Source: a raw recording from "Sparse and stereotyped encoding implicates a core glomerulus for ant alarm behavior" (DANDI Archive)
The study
The authors image odour-evoked calcium signals in the antennal lobe, the first smell centre of the brain, in living clonal raider ants. They ask how alarm pheromones are represented across glomeruli and how alike this is between individuals. The collection covers alarm pheromones, general odorants and a paraffin oil control in many ants.

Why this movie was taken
It is one trial of the unilateral alarm pheromone set, in one worker (97-104 days adult; ObirOrco-QF2, 15xQUAS-GCaMP6s, ie1-DsRed). 48% 4-methyl-3-heptanol was given from 2.3 to 7.3 s. GCaMP6s in olfactory sensory neuron axons brightens as calcium rises. Right antennal lobe; up is lateral, right is anterior, though the picture may be rotated or mirrored. Left panel: fluorescence, dim planes brightened. Right panel: largest dF/F among planes against the first two volumes, black 0% or less to white +167%; falls are not shown. Two-photon maximum projection of 8 of 33 planes (15 µm apart, 35-140 µm deep), so depths overlap. 40 volumes, about 1.2 s apart, 0-47.18 s; 0.385 µm per pixel. Sideways shifts were corrected, bleaching was not; movement or depth drift can cause speckle, patches or bright edges on the right.

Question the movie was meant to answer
Does fluorescence in the antennal lobe change around the odour pulse, and if so where, when and for how long?

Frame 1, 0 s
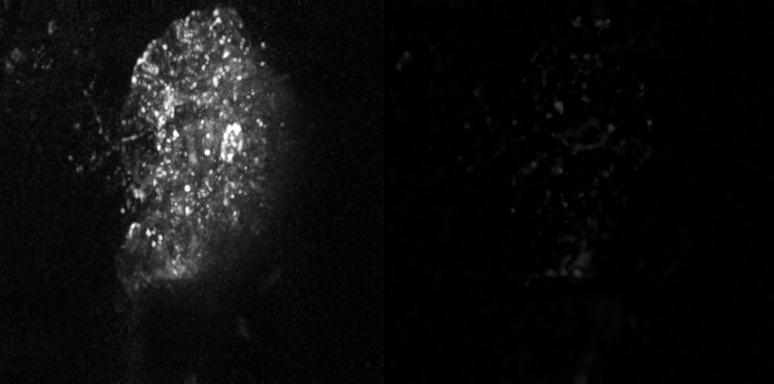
The antennal lobe is resting before the odour arrives, and what we see of it is the sensory input: axon terminals of olfactory sensory neurons expressing GCaMP6s under Orco control. Orco is the co-receptor that partners the tuned odorant receptors, so the label should cover most odorant-receptor neurons while leaving projection neurons and local interneurons dark. In insects generally, axons sharing a receptor converge on one glomerulus; there they excite projection neurons, and local interneurons adjust the exchange. Clonal raider ants have about 500 glomeruli, an expansion thought to serve chemical communication.

GCaMP6s already outlines the lobe as a dense, granular neuropil, with many bright puncta that are probably axon bundles or varicosities with high resting calcium or more indicator. Brightness here is therefore not evidence of firing, and glomerular borders blur because several depths overlap.

The dF/F map is nearly black, with only faint specks and a weak curved band near the lobe's centre. Because this volume is part of its own baseline, that darkness is partly built in, and the traces probably reflect noise or slight movement. The coming pulse of 4-methyl-3-heptanol, an alarm pheromone, tests whether calcium rises in a few glomeruli or across many, and how long it lasts.

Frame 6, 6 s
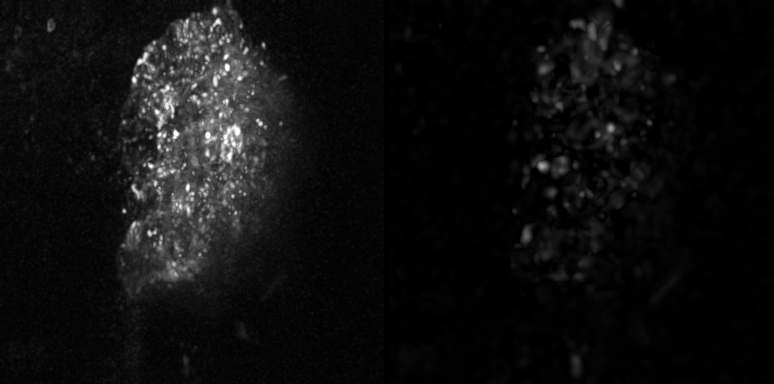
The sensory axons have been under odour for almost 4 s, yet no lasting calcium response stands out. The dF/F map brightens in scattered patches across the lobe at about 2 s, weakens and shifts toward the medial end, is nearly dark by 5 s, then fills with patches again now. Axons driven by a steady pulse should brighten in the same glomeruli and stay bright across volumes, because GCaMP6s decays slowly. The first rise also coincides with pulse onset, leaving little time for odour delivery and indicator build-up.

Tissue movement explains this better: fine processes beside the lobe fade and the bright central cluster changes form at 6 s, as if the brain had moved in depth. Body or gut movements are a possible cause. A few rounded, glomerulus-sized spots do recur at 2 and 6 s, but they dim between, so they probably mark structures moving through the imaging planes. A weak or delayed response could still be hidden; persistence in one place would reveal it.

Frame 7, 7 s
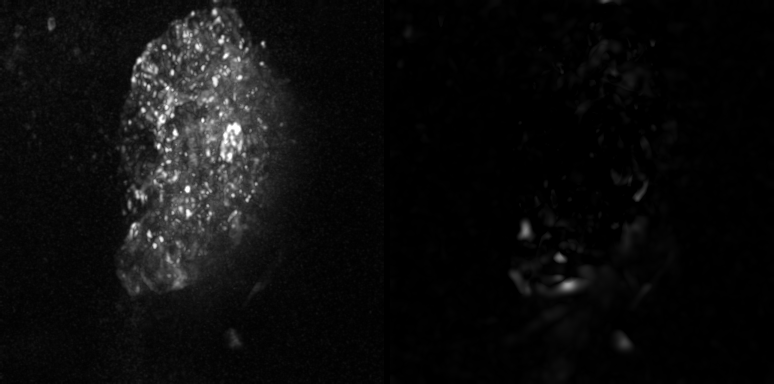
The sensory axons are reaching the end of the odour pulse, and the scattered rises seen at 6 s have almost all gone within one volume. Calcium clearance is unlikely to explain this: the odour is still on, GCaMP6s usually fades over a second or more, and rounded spots across the lobe vanish together. Meanwhile the bright central cluster regains its compact, ring-like form, as if the tissue had moved back toward its baseline depth. This strengthens the movement reading of the 6 s patches.

One small spot near the posterior medial edge stays bright through both volumes, making it the best candidate so far for a glomerulus receiving real pheromone input. It is not secure: curved bright edges now appear along the medial end beside it, and structures outside the lobe change as well, so this end may still be displaced. If those axons are truly active, the spot should hold its place and fade smoothly after the pulse.

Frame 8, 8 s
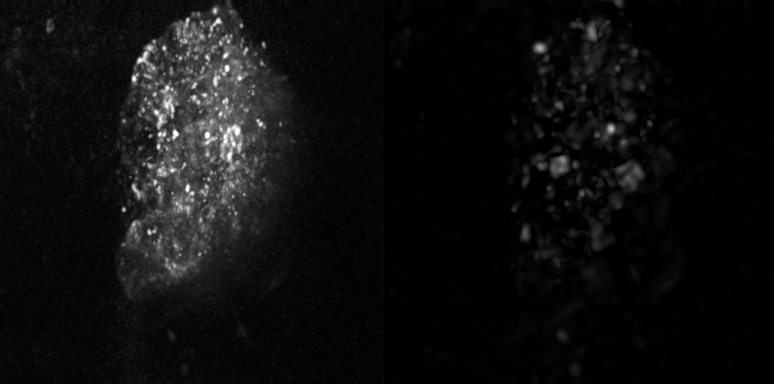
The sensory axons of a few glomeruli probably begin to answer the pheromone now, about 1.2 s after the pulse was due to end. A rounded anterior mid-lobe patch about 9 µm across rises roughly 40% in one volume, and a 4 µm spot near the posterior lateral edge rises about 75%. The lag does not argue against a response: with this method in this species, calcium rises were typically not detected in the first five volumes, and the peak was taken from volumes 9-14 (PMC11265976). In another trial of this odour in this ant, rises begin in the same volume at both matching places.

Movement still adds its own signal. Dim patches return across the lobe as at 6 s, including a second, more posterior mid-lobe patch that had come and gone with them. Meanwhile the medial end's bright edges vanish, puncta there drop out and the central cluster loses its ring-like form. Neuropil brought into the imaged planes explains these wider rises better than broad recruitment.

The posterior medial spot holds its place but is dimmer, which fits falling calcium or the same displacement. It remains a weaker candidate.

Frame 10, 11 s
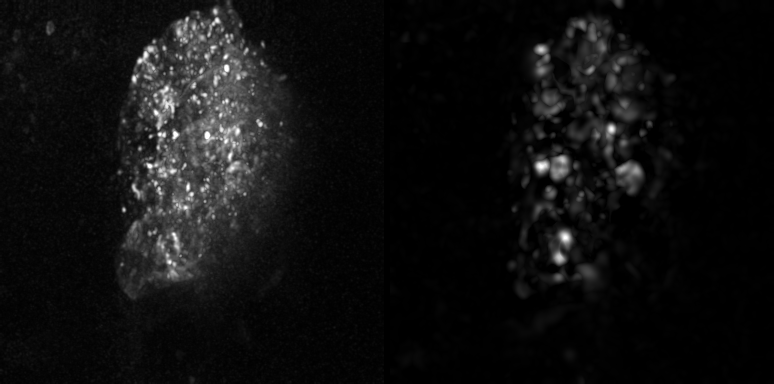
The sensory axons of the anterior mid-lobe glomerulus strengthen and hold their rise, reaching about 65-70% above baseline at 10-11 s, and the posterior lateral spot reaches about 85%. Both began in one volume, at 8 s, and keep their places, as calcium in converging axons should. Growth for nearly 4 s after the pulse is compatible with a pheromone response: in earlier recordings of this kind the peak was taken from volumes 9-14 (PMC11265976), and this odour drives rises at the matching places in another trial of this ant with much the same start. Odour lingering near the antennae or sustained firing could carry them past the pulse.

The posterior mid-lobe patch also brightens, joined by a compact spot just posterior to it. These are less secure, because both flickered with movement earlier and their matching place stays nearly dark in that other trial. By 11 s the central cluster has largely disappeared, the medial end has changed texture with two new bright spots, and dimmer rises spread through the lateral half, so displaced neuropil contributes widely.

The posterior medial spot has nearly faded. A real response would do this, but at a displaced end it cannot confirm one.

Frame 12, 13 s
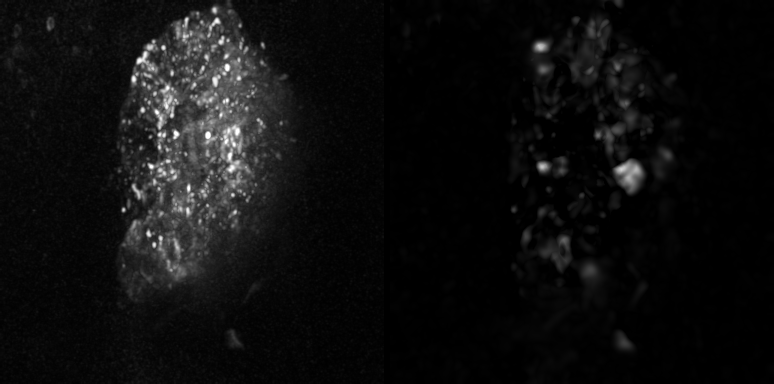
The sensory axons of the anterior mid-lobe glomerulus reach their strongest rise so far, about 90% above baseline, almost 6 s after the pulse. The patch is filled and sharply bordered, as terminals packed into one glomerulus should look. The posterior lateral spot also stays high, at nearly 90%.

The posterior mid-lobe patch behaves differently. It is bright at 12 s but mostly gone one volume later, and many dim rises across the lobe vanish with it. The tissue moves partly back toward its starting position in the same volume: puncta resemble the first volumes more closely, and the central cluster partly reforms. The structure beyond the medial end seen at 12 and 13 s had also been there at 4 and 7 s, so it marks a recurring position.

This movement works as a test. Signals made by displacement should weaken when the brain comes back toward baseline, as the posterior patch does; the anterior glomerulus and the posterior lateral spot instead persist. They are therefore likely calcium responses to 4-methyl-3-heptanol, although lingering odour or slow receptor shut-off could set how long they last.

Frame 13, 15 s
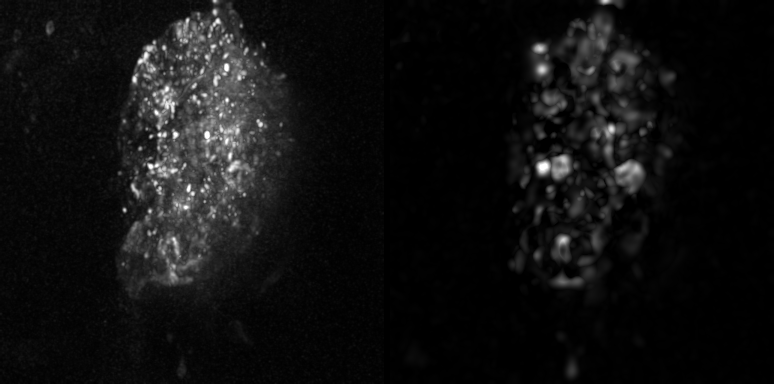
The sensory axons in the anterior mid-lobe glomerulus still hold their rise about 7 s after the pulse. The patch keeps its place at about 80% above baseline, slightly below its level at 13 s, which could be the start of calcium clearance, though one volume cannot show that. The posterior lateral spot also stays near its 13 s level, through a change in tissue position that alters most of the map.

The posterior mid-lobe patch returns in its old place as a filled, rounded patch, with the compact spot beside it brighter too. A glomerulus repeatedly slipping in and out of the sampled depths would do this, since the planes lie 15 µm apart. Movement gates this signal, although calcium there need not be unchanged.

Movement is clearly active now, away from the starting position again. Dim rises, many of them rings and arcs, spread across the lobe in a single volume, while puncta rearrange, a new bright edge forms at the medial end and the structure beyond it shifts posteriorly. These widespread rises are therefore unlikely to be broad recruitment of axons by the pheromone.

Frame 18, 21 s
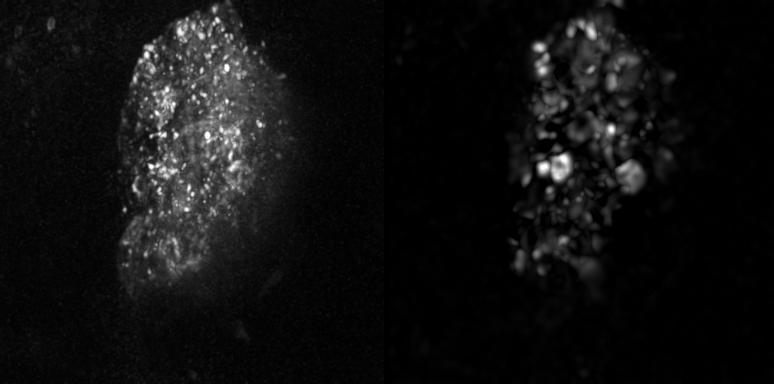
The sensory axons of the anterior mid-lobe glomerulus remain raised more than 13 s after the pulse, but lower than at their peak: from about 80% above baseline at 15 s to 60% at 19 s and 73% at 21 s. This uneven decline suits a slowly ending response with movement superimposed. GCaMP6s alone should fade faster, so lingering pheromone or prolonged firing probably sustains it; in another trial of this odour in this ant, the matching glomerulus also stays bright for tens of seconds. The posterior lateral spot holds near 100%.

The posterior mid-lobe patch, which had been coming and going, now stays bright in every volume, and many dim rises across the lateral half persist with it. That fits a brain resting at a new depth better than many axon groups all failing to recover.

Smaller movements continue. The compact spot and the posterior patch beside it partly trade brightness, and at 19 s the spot is strong and the patch weaker just as the structure beyond the medial end returns. They probably lie at different depths, so these fluctuations need not be firing.

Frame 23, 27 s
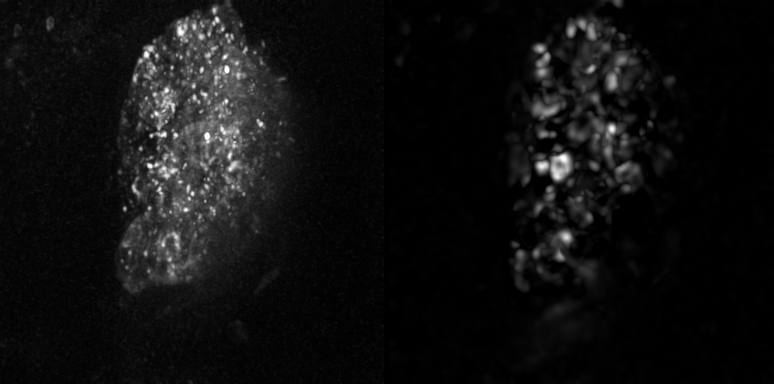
The sensory axons of the anterior mid-lobe glomerulus lose much of their rise between about 14 and 20 s after the pulse. It falls from 73% to about 46% above baseline at 22 s, reaches 32% at 25 s and stands at 42% by 27 s, losing its filled, rounded shape. The step at 22 s and the partial recovery probably come from movement, but they sit on a decline that has run since the peak at 13 s, as expected if the response is ending. The posterior lateral spot also dims, from about 100% to below 80%.

The posterior patch, with its compact neighbour, stays bright in every volume. It could reflect prolonged activity, but it has followed movement throughout, so a lasting depth shift is at least as likely.

Movement is again visible at the medial end. Structures beyond it appear and vanish at 22 to 24 s, then at 25 s its outline sharpens while new dF/F spots and arcs form inside, probably newly sampled neuropil rather than late firing.

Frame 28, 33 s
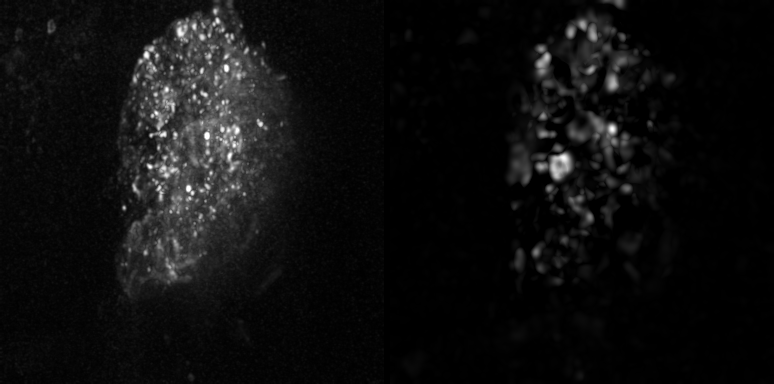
The sensory axons of the anterior mid-lobe glomerulus are almost back to rest 25 s after the pulse. Their rise flickers at 29 to 31 s but continues downward, to about 16% by 33 s, so the response there has largely ended. The posterior lateral spot is about half its peak.

The posterior mid-lobe glomerulus keeps its rise with almost no decay, unlike these two, and a lasting depth shift remains the simplest reason. The patch is brighter at its rim than its centre. In hornets, labelled sensory axons end in the outer rim of their glomeruli (PMC5469875), so this may be glomerular anatomy, but an edge displaced in depth could look similar.

At 33 s the compact neighbour dims by half and a patch in the posterior lateral lobe collapses, while the posterior glomerulus itself hardly changes. Medial rises vanish and puncta there become streaky in the same volume, so movement probably gates these losses. No new, delayed pheromone response emerges.

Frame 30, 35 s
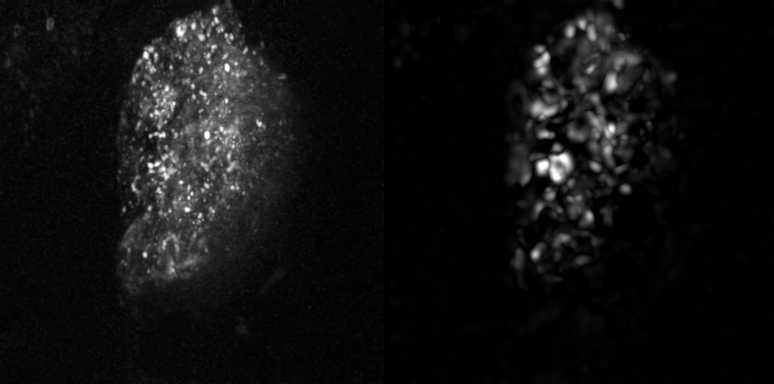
The sensory axons regain the rises they lost at 33 s, now almost 28 s after the pulse. The posterior glomerulus's compact neighbour rebounds within one volume and stays bright, while the posterior lateral patch returns in its old place at 34 s and strengthens by 35 s. This reversal supports movement gating those earlier losses, since restored sampling brings back signal without new firing.

The posterior glomerulus itself changes little at first, then brightens with its darker centre intact. Its rim therefore looks like a stable structure, though that does not show whether its calcium is high. It rises together with its neighbour this time, so the two do not always trade brightness.

Dimmer patches and arcs spread back across the lobe by 35 s, puncta regain nearly the arrangement they had just before 33 s, and central puncta thin out again. The brain has probably settled back to its displaced resting depth. The anterior mid-lobe glomerulus does not return with these patches, staying below about 15%. Its fall is therefore not simply part of this positional gating, and fits a response that has ended.

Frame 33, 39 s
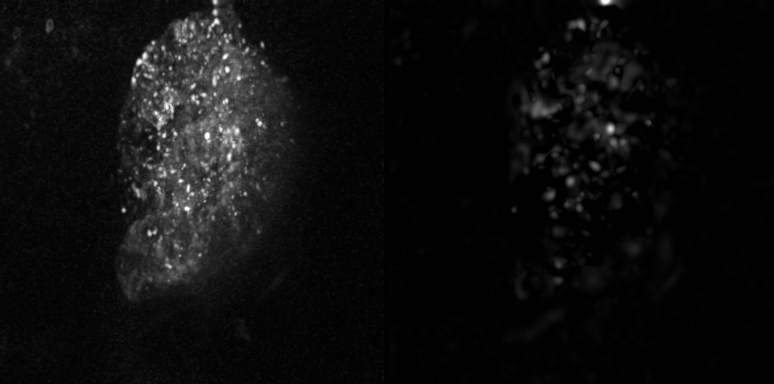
The sensory axons of the posterior mid-lobe glomerulus keep their rise, with its bright rim, through 38 s, then lose it almost completely by 39 s, together with the compact neighbour and most patches elsewhere in the lobe. Independent axon populations would hardly all stop firing and clear their calcium together within about 1.2 s, more than 30 s after the pulse.

A movement in depth explains this better, and its direction is readable: puncta across the lobe now resemble the first volumes more closely than at any time since 13 s. The brain has moved partly back toward its baseline position, and the rises created by displacement vanish with it. The medial end gains a cleaner outline, and a beaded strand, perhaps an axon bundle, brightens at the lateral tip, which argues against an exact return.

The comparison with 13 s helps. The brain also moved back then, yet the anterior mid-lobe glomerulus and the posterior lateral spot stayed bright; now the first is near rest and the spot falls from about 56% to 6%. Their raised calcium has probably largely cleared. A small spot farther anterior in mid-lobe survives, and the posterior lateral patch remains faintly; neither is tied to the odour.

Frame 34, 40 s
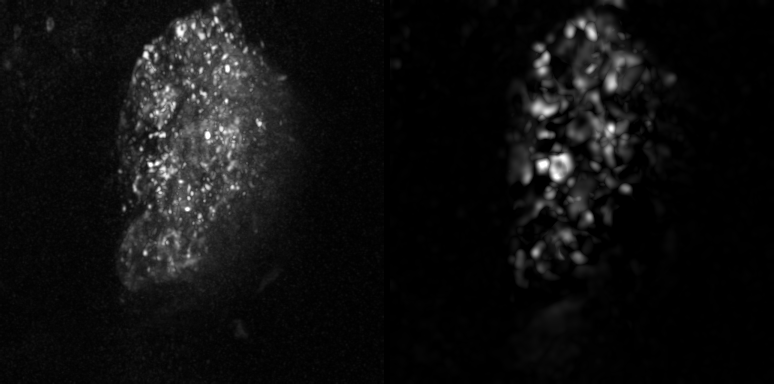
The sensory axons of the posterior mid-lobe glomerulus regain their whole rise within one volume, almost 33 s after the pulse. The glomerulus returns in its old place with the same bright rim and darker centre, beside its compact neighbour, and raw fluorescence there brightens too. A burst of firing could raise GCaMP6s this fast, but it would hardly restore the same pattern just after so abrupt a loss.

The 39 s collapse was therefore probably a brief move back toward the baseline depth, now reversed. The beaded strand at the lateral tip, which brightened with the collapse, fades now, and the medial end loses its clean outline as rises refill it. The posterior lateral patch and the bright patches near the anterior lateral side also recover much as they were at 38 s, so the brain has come back close to its earlier displaced position.

The recovery shows that this glomerulus's signal depends strongly on tissue position. It does not reveal whether its calcium is above rest, but nothing in this return is timed to the pheromone. The anterior mid-lobe glomerulus, by contrast, does not come back.

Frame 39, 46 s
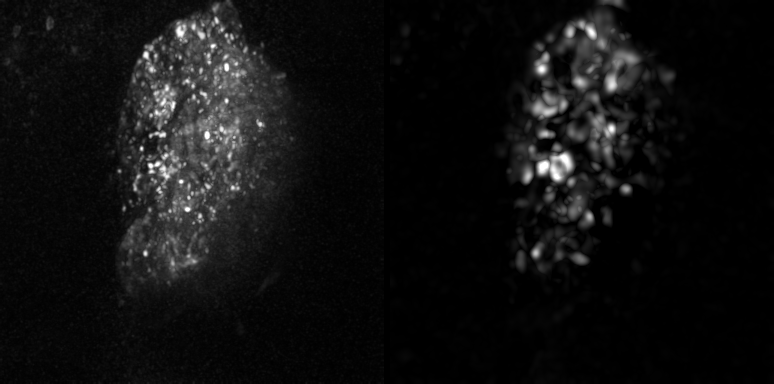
The sensory axons settle back into a nearly fixed map of rises by 42 s and hold it to 46 s, almost 39 s after the pulse. At 41 s many patches dim together but unequally: the posterior mid-lobe glomerulus keeps its rim, while its compact neighbour and the posterior lateral patch lose more. A curved strand appears outside the anterior medial edge in that volume and is gone by 42 s, when the patches recover in their old places. This looks like a smaller version of the 39 s movement in depth, with structures at different depths affected differently.

The glomerulus and its neighbour then stay bright without decay. Sustained firing remains possible, but a stable displaced depth explains both the persistence and the faithful return after each dip.

The two earlier candidates behave otherwise. The anterior mid-lobe glomerulus stays near rest, and the posterior lateral spot goes on fading slowly, to about 35% by 46 s, while its surroundings hold. A rise just after the odour followed by decline is what a pheromone response should leave behind, and the unchanging map is not.

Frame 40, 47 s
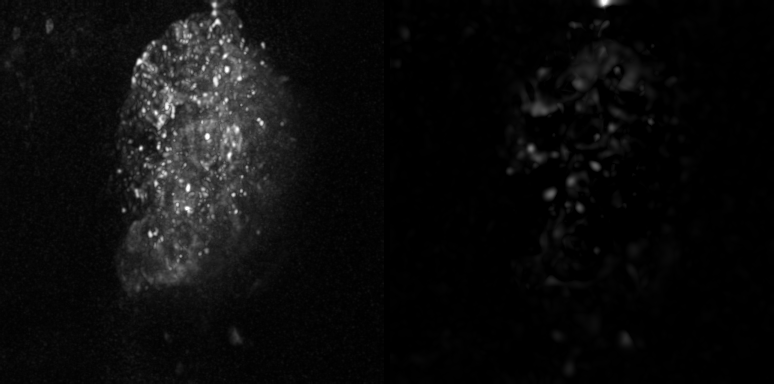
The sensory axons lose almost their whole map of rises in the last volume, nearly 40 s after the pulse. The posterior mid-lobe glomerulus goes from its bright, rimmed form to almost nothing, and its compact neighbour and the lateral patches collapse with it. GCaMP6s in separate axon populations would not clear so completely and in step within 1.2 s.

The brain has probably moved partly back toward its starting depth, as at 39 s. Puncta resemble the first volumes again, and a faint rounded outline reappears in mid-lobe where the ring-like central cluster lay at the start. The beaded strand brightens at the lateral tip, the medial end smooths, and the structure beyond it reappears. The few dim spots left do not clearly match the earlier patches.

Near its starting position the lobe is thus almost dark in dF/F, so little calcium rise remains in the sampled axons and tissue position set most of the long-lasting map. The anterior mid-lobe glomerulus and the posterior lateral spot, bright in a similar partial return at 13 s, are now both near zero. This supports a rise after the odour that has since ended.

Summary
Olfactory sensory neurons carry odour information into the antennal lobe. In insects generally, axons sharing a receptor converge on one glomerulus, so GCaMP6s in them should brighten together when their odorant arrives. Here two kinds of signal overlap. Brief, scattered rises at 2 and 6 s, nearly gone at 5 and 7 s, came and went with movement. From 8 s, just after the 2.3-7.3 s pulse, an anterior mid-lobe glomerulus and a small posterior lateral spot brightened. The glomerulus peaked near 90% at 13 s, fell to half by about 22-25 s and was near rest by 31-33 s; the spot reached about 110% and faded more slowly. Both stayed bright at 13 s, when the brain moved partly back toward its starting position. A posterior mid-lobe glomerulus, its compact neighbour and many dim patches behaved differently: they vanished or weakened at such returns (13, 39, 47 s) and otherwise stayed bright without decay, so displacement in depth probably made most of that map.

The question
Yes, probably. Calcium most likely rose in axons of one anterior mid-lobe glomerulus from about 8 s, peaking at 10-15 s and lasting about 20 s, and in a small posterior lateral spot. The late start is usual: in this preparation rises were typically not detected in the first five volumes, and 4-methyl-3-heptanol responses were sparse (PMC11265976). In another trial of this odour in this ant, both places light up from the same volume, while the posterior mid-lobe place stays nearly dark. Two other ants given this odour also show one dominant mid-lobe patch from about 8 s with slow decay, although I cannot prove it is the same glomerulus. The brief posterior medial spot (5-10 s) remains a weak candidate. Movement makes exact amplitudes and end times uncertain, no paraffin oil trial was compared, and other small responses could be hidden.

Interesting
First, the anterior glomerulus's rise outlasts the pulse by tens of seconds, and longer still in the other trial. GCaMP6s alone should fade faster, so lingering odour or continued firing is likely. I am fairly confident of the slow course, less of its cause; measuring odour at the antenna or recording sensilla would test it.

Second, the posterior mid-lobe glomerulus is brighter at its rim than its centre, and regains this form at 40 s. Sensory terminals may be concentrated in its outer layer, as in hornets (PMC5469875). I am moderately confident in the pattern; finely spaced optical sections with a synaptic marker could test it.

Third, the lobe drifts from its starting position and jumps partly back at 13, 39 and 47 s. Gut or muscle contractions could cause this. A beaded strand at the lateral tip, perhaps an axon bundle, is brightest at 39 and 47 s but also shows at 15 s, so it does not mark these jumps alone. Filming the body, paraffin oil trials and a calcium-independent label in the same axons would help separate movement from calcium.

